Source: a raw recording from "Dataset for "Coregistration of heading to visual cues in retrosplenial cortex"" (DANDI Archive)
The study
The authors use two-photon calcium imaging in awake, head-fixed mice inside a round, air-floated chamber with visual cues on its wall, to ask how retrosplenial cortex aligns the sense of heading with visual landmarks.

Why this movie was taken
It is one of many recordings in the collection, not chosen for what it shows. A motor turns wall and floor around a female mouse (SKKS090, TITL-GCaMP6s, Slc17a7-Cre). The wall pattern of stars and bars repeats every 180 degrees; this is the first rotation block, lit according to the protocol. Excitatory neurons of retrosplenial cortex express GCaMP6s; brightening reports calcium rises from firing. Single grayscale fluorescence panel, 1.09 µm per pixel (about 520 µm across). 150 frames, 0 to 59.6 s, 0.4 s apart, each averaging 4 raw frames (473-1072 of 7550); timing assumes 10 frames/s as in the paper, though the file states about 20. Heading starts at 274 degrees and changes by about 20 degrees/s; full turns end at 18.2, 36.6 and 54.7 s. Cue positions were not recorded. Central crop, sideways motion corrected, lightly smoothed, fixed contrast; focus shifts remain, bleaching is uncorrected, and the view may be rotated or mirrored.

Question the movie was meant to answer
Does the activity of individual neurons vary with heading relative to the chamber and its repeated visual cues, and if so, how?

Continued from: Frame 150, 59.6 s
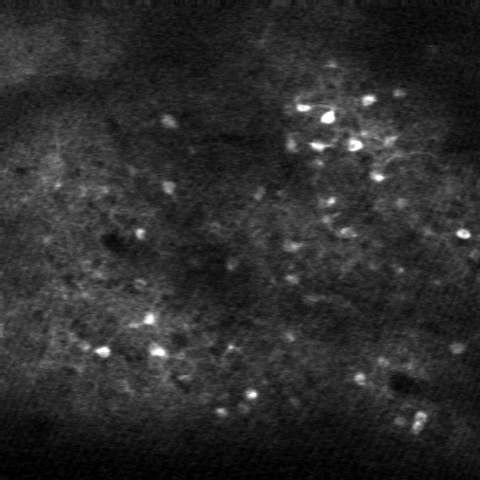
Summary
Retrosplenial neurons are thought to combine an internal sense of heading with visual landmarks, and GCaMP6s brightens when they fire. With the head fixed, the turning chamber supplies mainly visual motion and cues. Over about 3.3 turns, a minority of neurons probably fired. The clearest were a left neuron at 2.0-2.4 s and one right of centre at 4.8-5.6 s; each brightened well beyond its surroundings and then dimmed over several seconds. A lower-right neuron near 16.4 s and the neuron beside the dark gap are less certain. The gap neuron rose at 2.0 s, from 16.0 to 16.8 s and again near 35 s. It spent long stretches at the display ceiling, faded by 52 s without its expected third rise, and reappeared at the same position at 59.2 s, so it had probably left the imaged plane.

Depth movement dominated much of the rest. Somata and neurites appeared or vanished together near 2, 6, 8, 16-18, 21, 30, 35, 40-41, 52 and 59 s, and the change at 16-18 s brought a largely different set of cells into view. Several lower-left cells visible at 0.0 s are dim or lost at 31.2 s and back at 59.6 s.

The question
This movie does not establish whether firing varies with heading. The closest candidate, the gap neuron, rose at nearly the same headings near 16 and 35 s. Around 35 s, similar-looking surroundings go with different brightness, which favours real firing, but it did not rise at 53-54 s. The star-shaped lower-left neuron, bright for most of the first 22 s, returned faintly at 40.4-42 s and strongly at 59.2 s, 75 to 105 degrees into those turns and near the heading of its jump at 4.8 s. Both returns came with field-wide depth shifts. The lower burster brightened again at 21.2 and 41.2 s, also within shared shifts and at progressively later headings.

No cell shown clearly repeated at half turns, which speaks only weakly against purely cue-driven firing because focus differed too. Averaged over cells, brightness at matching headings is only weakly alike, and a recording of another mouse whose chamber stayed still shows likeness of similar size at nearby delays. With three full turns and no depth correction, missing repeats do not show that tuning is absent.

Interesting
First, the two clearest bursts came in the first 6 s and did not recur. If rotation began shortly before, these neurons may signal motion onset or arousal, then adapt; the left one may also have left the plane. Confidence is low; repeated starts and stops, with pupil and stepping recorded, would test it.

Second, depth changed both abruptly and slowly. Shifts occurred at many headings, and shared brightening was also common in the recording with a stationary chamber, so it does not require rotation, although there some of it could be synchronous firing. Running is known to shift the imaged depth by several micrometres in mouse visual cortex [PMC7318612], so stepping could cause the jumps here, and slow changes in brain volume the drift. I am confident of movement, not its cause; volumetric imaging with a calcium-insensitive marker and movement tracking would separate these.

Third, two upper-right neurons are visible throughout while most others come and go. Both are often at the display ceiling, which hides their changes; one nevertheless falls to less than half its brightness by 52.0 s and recovers by 57 s, and the other swings repeatedly. They may fire often, express more sensor or be unhealthy. I am fairly sure that they persist, unsure of the reason. Simultaneous electrical recording, or imaging during silencing followed by histology, would distinguish these.

